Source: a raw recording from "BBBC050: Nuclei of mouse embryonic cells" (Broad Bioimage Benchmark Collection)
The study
3D fluorescence time-lapses of 15 live early mouse embryos, from a set imaged from the fertilized egg towards the blastocyst, were published as a benchmark for nucleus segmentation. Eleven embryos carry H2B-mRFP1 (IX71 microscope) and four carry H2B-mCherry (CV1000 microscope); "train" and "test" name these two sets, not treatments.

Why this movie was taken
It is one recording of the collection, not chosen for what it shows. One embryo expresses histone H2B-mCherry (grey), which marks chromatin, including that of any polar bodies; cell outlines are not labelled. No treatment or stimulus is recorded. CV1000, 20x oil lens. Each frame is a maximum projection of 51 planes 2.0 µm apart, so nuclei at different depths can overlap. Field 90 x 93 µm, 0.2 µm per pixel (0.8 µm raw, enlarged 4x). There are 11 frames, 8 h 20 min apart, from 0 to 83 h 20 min after imaging began; times are inferred from file names and the stated 10 min interval. Whole divisions and movements can fall between frames, and single nuclei cannot be tracked reliably. Time since fertilization is unknown. Light smoothing, one fixed contrast with gamma 0.55 (brightest spots clip); no registration or bleaching correction.

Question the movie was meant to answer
No specific one is recorded; how do the number, size, shape, brightness and arrangement of the labelled nuclei compare from frame to frame?

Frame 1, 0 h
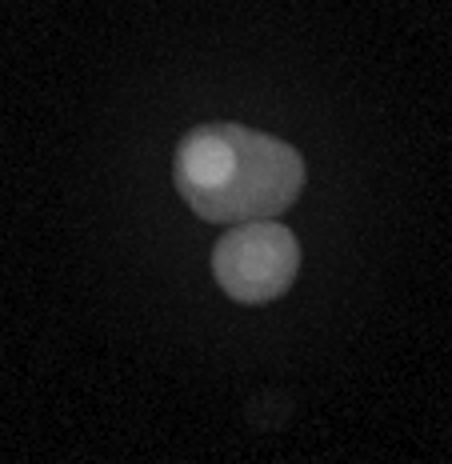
This is a preimplantation mouse embryo, which normally begins as one large cell whose maternal and paternal genomes sit in separate pronuclei. These replicate their DNA, come together near the cell centre and enter the first mitosis. In mouse embryos generally, cleavage then divides the cytoplasm without growth, so cells and nuclei get smaller, until compaction and the outer-inner split produce a blastocyst after about three and a half to four days. H2B-mCherry enters nucleosomes, so it shows where chromatin is and how it is packed; cell borders and fates must be inferred. The series lets us follow nuclear number, size and arrangement over the next 83 h.

The embryo is probably a late one-cell zygote with its pronuclei apposed. Two very large, smooth, diffusely labelled nuclei, one about 17 µm across and one oval, about 26 by 20 µm, meet in projection, indicating decondensed interphase chromatin. The larger may be paternal, as is usual in mouse, but the label cannot show parentage.

The brighter, round body about 10 µm wide lies wholly within the oval pronucleus's outline, and a weaker bright centre marks the other. All three companion embryos also carry such bodies within a pronuclear outline, so it is more probably a nucleolus precursor body than a polar body lying above. Mouse pronuclei typically fuse small precursor bodies into one large one (PMC6101414), and tagged H2B can enter nucleoli in cultured human cells (PMC6165600); reporter held there may not be on chromatin. The very faint 8 µm patch farther away is the better candidate for a degenerating polar body. A two-cell embryo with its nuclei stacked in depth is unlikely but not excluded.

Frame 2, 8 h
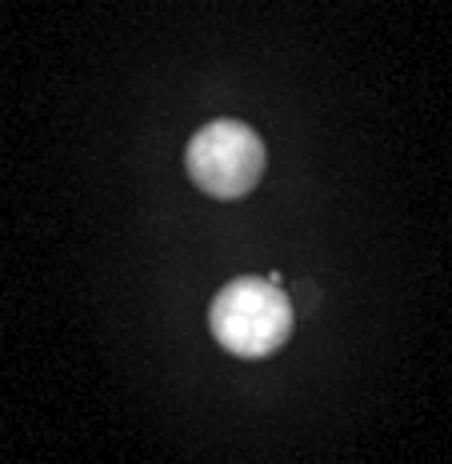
The embryo has very probably completed its first division and is now a two-cell embryo in interphase. The unequal, touching pronuclei have been replaced by two nearly equal round nuclei, each 16-17 µm across, with centres about 31 µm apart. This is what you expect when both parental genomes share one spindle and each daughter rebuilds a single nucleus; the mitosis itself fell between frames, and the membrane between the cells is unlabelled. A companion embryo is caught in a one-cell mitosis at the same hour, which supports this timing.

The H2B-mCherry signal is much stronger, about double when summed over the projection, probably because the reporter kept accumulating and is now concentrated in compact nuclei. The single 10 µm intranuclear body has gone, as expected if it was a nucleolus precursor body taken apart at mitosis. One nucleus is brighter and holds three rounded foci, possibly re-formed precursor bodies or the chromatin around them; in early two-cell mouse nuclei, pericentromeric DNA lies mostly at the edges of such bodies (PMC3517311). A 3 µm speck beside the brighter nucleus could be a micronucleus or a polar-body fragment, and the faint patch near it a degenerating polar body.

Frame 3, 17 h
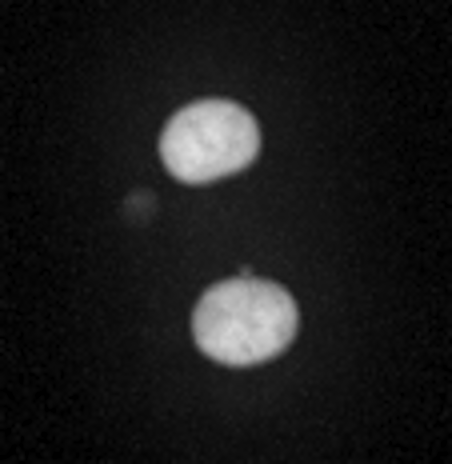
The embryo is still at the two-cell stage, with both blastomeres in interphase and their nuclei enlarging. Each nucleus has gone from a circle of 16-17 µm to an oval, about 20 by 17 µm in one cell and 21 by 18 µm in the other, with smooth edges and no condensed chromosomes. The long interval fits the mouse two-cell cycle, where a long G2 follows S phase and the major wave of embryonic transcription begins. Nuclear import and chromatin decondensation probably drive the swelling, but H2B cannot show cycle phase or transcription.

The two nuclei now have similar brightness, and the formerly brighter one has dimmed and lost its three foci while the other became slightly brighter. Opposite changes in the two cells argue against bleaching as the whole cause; dispersal or dilution of H2B-mCherry in one cell and continued accumulation in the other would fit. The loss of the foci does not settle whether they were nucleolus precursor bodies or chromatin.

A dimmer speck still adjoins the same-positioned nucleus, favouring a micronucleus slightly. A faint body of about 6 µm now lies near the other nucleus. The faint patch seen at 8 h is no longer beside its nucleus, so this is perhaps the same polar body, displaced by drift or embryo rotation.

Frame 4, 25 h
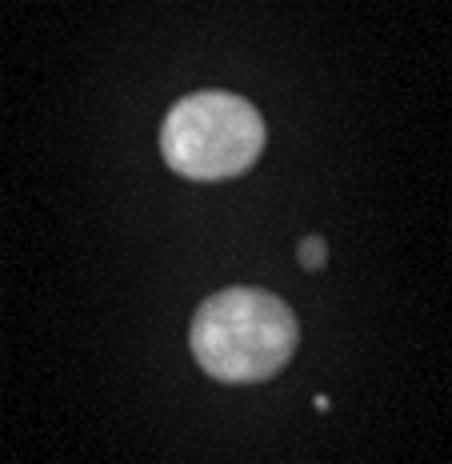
The embryo is still at the two-cell stage, with both blastomeres in a prolonged interphase. Each retains one smooth-edged nucleus, grown only slightly to about 21 by 19 µm and 22 by 20 µm, so most of the swelling came earlier. Two-cell blastomeres have now been seen for about 17 h, compatible with the usual long G2, although delay or arrest cannot be excluded.

Chromatin is being reorganized: one nucleus shows four or five bright patches, several micrometres across, against a slightly dimmer nucleoplasm, and the other has one prominent patch. These may be pericentromeric heterochromatin gathering around nucleolus precursor bodies, as reported in late two-cell mouse embryos. Early prophase is possible, but there are no chromosome threads.

The speck beside one nucleus is gone, while a brighter 3-4 µm body lies well away from both nuclei. If they are the same, my micronucleus reading weakens in favour of a polar-body fragment. The 6-7 µm body across the embryo may be the polar body, displaced by drift or embryo rotation.

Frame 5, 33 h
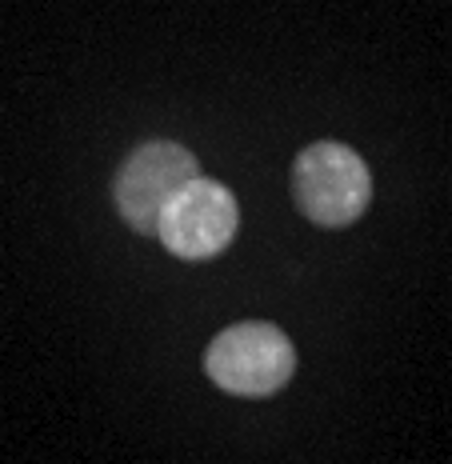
The embryo has almost certainly completed its second cleavage and is now at the four-cell stage, with both blastomeres having divided unseen between frames. The two nuclei of about 21 by 19 µm have been replaced by four round or oval ones, each 16-19 µm across, with smooth edges and no mitotic chromosomes. This rules out the two-cell arrest I left open. Each daughter has probably inherited about half its parent's cytoplasm and rebuilt a smaller nucleus. Two nuclei overlap in projection, so the cells do not lie in one plane, compatible with the common tetrahedral arrangement.

Chromatin is also more finely compartmented: two nuclei show several compact foci, 1-2 µm wide, instead of the broad patches seen earlier. These are probably chromocentres, clusters of pericentromeric heterochromatin. The largest nucleus is dim and featureless, perhaps because it lies deeper, although reporter content or cycle phase could differ.

Neither small extra body is clearly visible; they may have degenerated, faded or become hidden.

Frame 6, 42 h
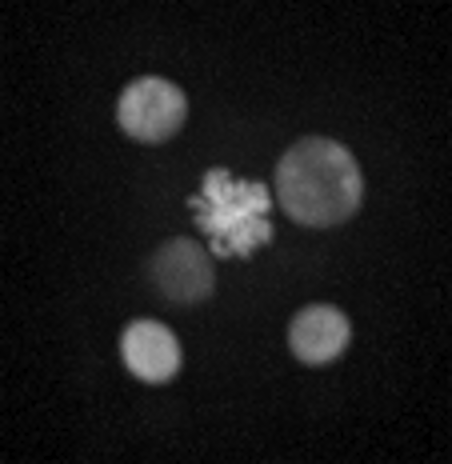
The embryo is passing from four to eight cells, and its blastomeres are now visibly out of step. Four nuclei only 12-14 µm across are probably the daughters of two blastomeres that divided between frames. A third blastomere is in mitosis, and the fourth keeps a large interphase nucleus, about 18 µm across, making six cells in all. Such asynchrony is normal in mouse cleavage, but parentage cannot be traced here.

The dividing cell gives the movie's first direct view of mitosis: its chromatin is condensed into a rosette about 17 µm wide, with chromosome arms radiating outward. This is probably late prometaphase or metaphase viewed along the spindle axis, with microtubules holding the centromeres near the middle while arms splay out. The spindle is unlabelled, and chromatid separation has not visibly begun.

The large nucleus has bright peripheral patches, probably heterochromatin, but no chromosome threads; it may be in late interphase. The faint small nucleus probably lies deeper, although lower reporter content is possible.

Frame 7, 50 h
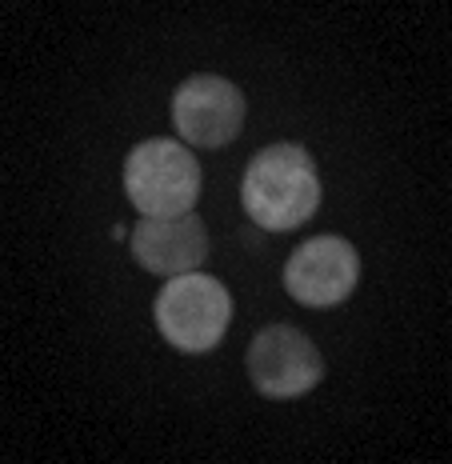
The embryo has probably finished its third cleavage and is now at the eight-cell stage, with all visible blastomeres in interphase. The metaphase rosette and the 18 µm nucleus are gone, so both lagging cells have probably divided between frames. I count seven nuclear outlines, but the largest has a notched edge and a curved internal band, which suggests two nuclei overlapping in depth; a seven-cell embryo is not excluded.

The nuclei are now similar in size, mostly 14-15 µm, compared with 12-14 µm in the freshly divided cells at 42 h. They have probably swollen by nuclear import and chromatin decondensation, which would also dilute H2B-mCherry and help explain their lower brightness, though bleaching may contribute. Several have a dim centre, possibly a histone-poor nucleolus.

Mouse embryos usually compact at this stage through E-cadherin adhesion and polarize. The nuclei still spread across much the same area, and unlabelled membranes leave compaction undecided. A 3 µm speck beside the cluster and a faint patch within it may be polar-body remnants.

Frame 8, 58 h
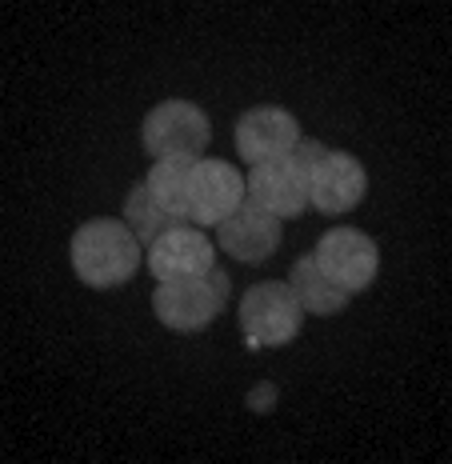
The embryo has very probably completed its fourth cleavage and is now at about the sixteen-cell stage, with every visible blastomere in interphase. I count sixteen overlapping nuclear outlines, which supports the eight-cell reading at 50 h, though the faintest are uncertain. The nuclei are smooth-edged and mostly 12-14 µm across, down from 14-15 µm, as each daughter rebuilds a nucleus in roughly half the cytoplasm.

The nuclei are on average about 20% dimmer, yet the signal summed over the projection falls only about 5%. The main cause is therefore probably that a nearly constant amount of H2B-mCherry is shared among twice as many nuclei, mixed with new unlabelled histone; large-scale bleaching is not needed, although overlap makes the sum approximate.

In mouse embryos this division usually produces the first inner cells, which tend towards inner cell mass, while polarized outer cells tend towards trophectoderm. One nucleus lies centrally here, but projection cannot show whether its cell is enclosed. The cluster keeps a similar overall extent, so compaction remains undecided.

The isolated 6 µm body outside the cluster is probably a polar body. The bright 3 µm speck touching a nucleus could be a polar-body fragment, a micronucleus or apoptotic chromatin.

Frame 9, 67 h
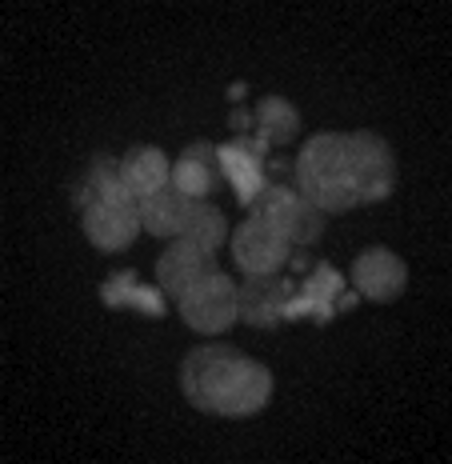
The embryo is probably partway through its fifth cleavage, between about 16 and 32 cells, and its divisions are again out of step. Most nuclei are in interphase and have shrunk from 12-14 to about 11-12 µm, as expected after further division. Overlap allows only a rough count of just over twenty chromatin masses.

Three bright, irregular masses, each about 12-13 µm long, are probably mitotic chromosomes. The wedge and the bent bar could be metaphase plates seen obliquely; the third is ragged, with small bodies beside it, suggesting unaligned or lagging chromosomes.

Several 3-4 µm bodies are new. They could be micronuclei from missegregation, which is common in cultured mouse embryos, or apoptotic fragments. A compact, bright 7 µm nucleus may be newly re-formed or pyknotic.

Two masses, about 20 by 16 and 18 by 14 µm, exceed every nucleus at 58 h. Internal contours suggest overlapping pairs, but polyploidy after failed division is possible. No blastocyst cavity can be identified from nuclei alone.

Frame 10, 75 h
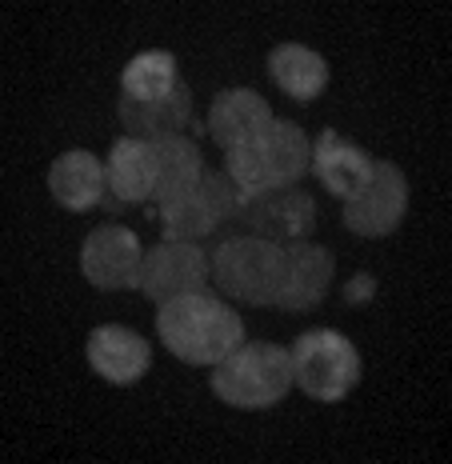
The embryo's three mitotic cells have left mitosis, probably by dividing, and nearly all visible cells are back in interphase. No condensed plate or bar remains. I count roughly 21 nuclei plus small bodies, but overlap hides others, so a completed 32-cell stage is not shown.

Several nuclei have widened from about 11-12 to 13-17 µm and dimmed, probably through decondensation and swelling. Flattening against an outer surface, as in trophectoderm, could also widen nuclei seen face-on. The smaller, brighter nuclei, 10-12 µm, lie mostly at the rim and may be recent daughters. The nuclei now spread over about 72 µm, from 67 µm; early cavity formation could do this, but so could movement or rotation.

Two ring-like nuclei surround histone-poor centres. The smooth one probably contains a large nucleolus; the irregular one could instead be entering mitosis.

Fewer 3 µm fragments remain, and the bright 7 µm nucleus is gone, leaving its identity open. A 6 µm outlying body could be a polar body or apoptotic fragment. No single nucleus matches the former 20 µm mass, favouring overlap over polyploidy.

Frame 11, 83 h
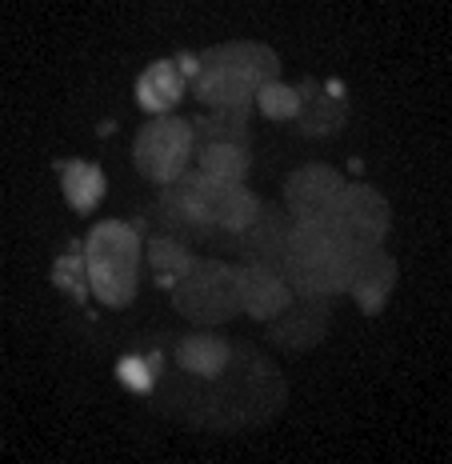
The embryo's cells are diverging: some nuclei are swelling and dimming while others condense or break up. A rough count still gives only twenty to twenty-five nuclei, so there is no clear sign of another cleavage round, although overlap hides some.

A very bright, compact 7-8 µm body with a small companion, a lobed cluster of fragments at the rim and several round bodies of 3-4 µm suggest apoptosis, in which caspases and nucleases collapse and divide the nucleus. Mouse blastocysts often lose some cells this way, but mitotic chromosomes or micronuclei could explain some of these bodies. The 10 µm nucleus with bright bands could be entering mitosis or dying.

Many other nuclei are broad, smooth and faint. The faintest area, about 26 by 20 µm, is sharply bounded and evenly labelled, with less than half the signal of the dim nuclei measured nearby. Cytoplasm around mitotic chromosomes in two companion embryos, and around the fragments of a disintegrating nucleus in a third, shows a similar low haze, as unbound reporter would once the nuclear envelope opens. The area is therefore more probably the cytoplasm of a mitotic or dying cell, perhaps linked to the compact body on its edge, than an enlarged, possibly polyploid nucleus; stacked deep nuclei are not excluded.

The nuclei have not spread farther: their longest span is about 76 µm, against about 81 µm at 75 h. The widest gap among them is about 10 µm, less than one broad nucleus, so the cavity I suggested at 75 h gains no support. A healthy blastocyst is not shown.

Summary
A mouse embryo cleaves without growing: its cells share out the zygote's cytoplasm, and each daughter rebuilds a smaller nucleus around its chromatin, reported here by H2B-mCherry. The embryo probably began as a zygote with two unequal pronuclei holding bright internal bodies, probably nucleolus precursor bodies (0 h). It had two cells from 8 to 25 h, while their nuclei swelled from 16-17 to 21-22 µm and chromatin gathered into patches, then four cells by 33 h. At 42 h six cells were out of step: four had small nuclei, one held a chromosome rosette in prometaphase or metaphase, and one kept a large interphase nucleus. The embryo then reached about eight cells (50 h) and about sixteen (58 h). At 67 h three cells were probably in mitosis, with small chromatin bodies nearby. Countable nuclei then stayed near twenty to twenty-five through 83 h, while some broadened and dimmed and others condensed or fragmented, probably partly by apoptosis. Neither a cavity nor a healthy blastocyst was shown.

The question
The movie answers this partly. Number is clear from 8 to 42 h (two, four, six), probable at 50-58 h, and only approximate from 67 h, when nuclei overlap. Nuclear size falls from 21-22 µm at 25 h to 11-12 µm at 67 h, with swelling within interphases (8-25 h, probably 42-50 h), then becomes very uneven at 75-83 h. Shape is mostly smooth and round, except for mitotic chromatin (42, 67 h) and lobed or fragmented bodies (83 h). The signal summed over the projection rises until 17 h, then falls by about half by 75 h, while nuclei dim further as each division shares the reporter; some condensed bodies stay bright, and bleaching, depth and overlap limit this comparison. Arrangement goes from apposed pronuclei to a crowded cluster, but projection hides inner and outer positions.

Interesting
First, late divisions may missegregate chromosomes. At 67 h a ragged mitotic mass has small bodies beside it, and fragments are seen again at 83 h. This could produce aneuploid, mosaic cells; confidence is low to moderate, since apoptosis looks similar. Imaging every few minutes with centromere, lamin and caspase reporters, then single-cell sequencing, would test it.

Second, the visible nuclear count stops doubling after about 58 h while condensed bodies appear. Cell death, slower cycling or light damage could contribute. The three companion embryos also end with only about twenty to thirty visible nuclei and with condensed or fragmented bodies, so overlap or shared culture and imaging conditions may contribute. I am fairly sure that no clear doubling is shown, but not of the cause. Counting in the original 3D stacks and comparing embryos given less light would help.

Third, reporter may reveal more than chromatin. The bright bodies inside pronuclei at 0 h recur in all four embryos and may be nucleolus precursor bodies holding H2B-mCherry. The faint 26 by 20 µm area at 83 h resembles the cytoplasmic haze of mitotic or dying cells in companion embryos more than a nucleus, although a polyploid nucleus from failed cytokinesis or endoreduplication remains possible. Confidence is moderate for the first and low to moderate for the second. A nucleolar marker in zygotes, and optical sections with membrane and lamin markers plus DNA-content measurement late on, would test them.

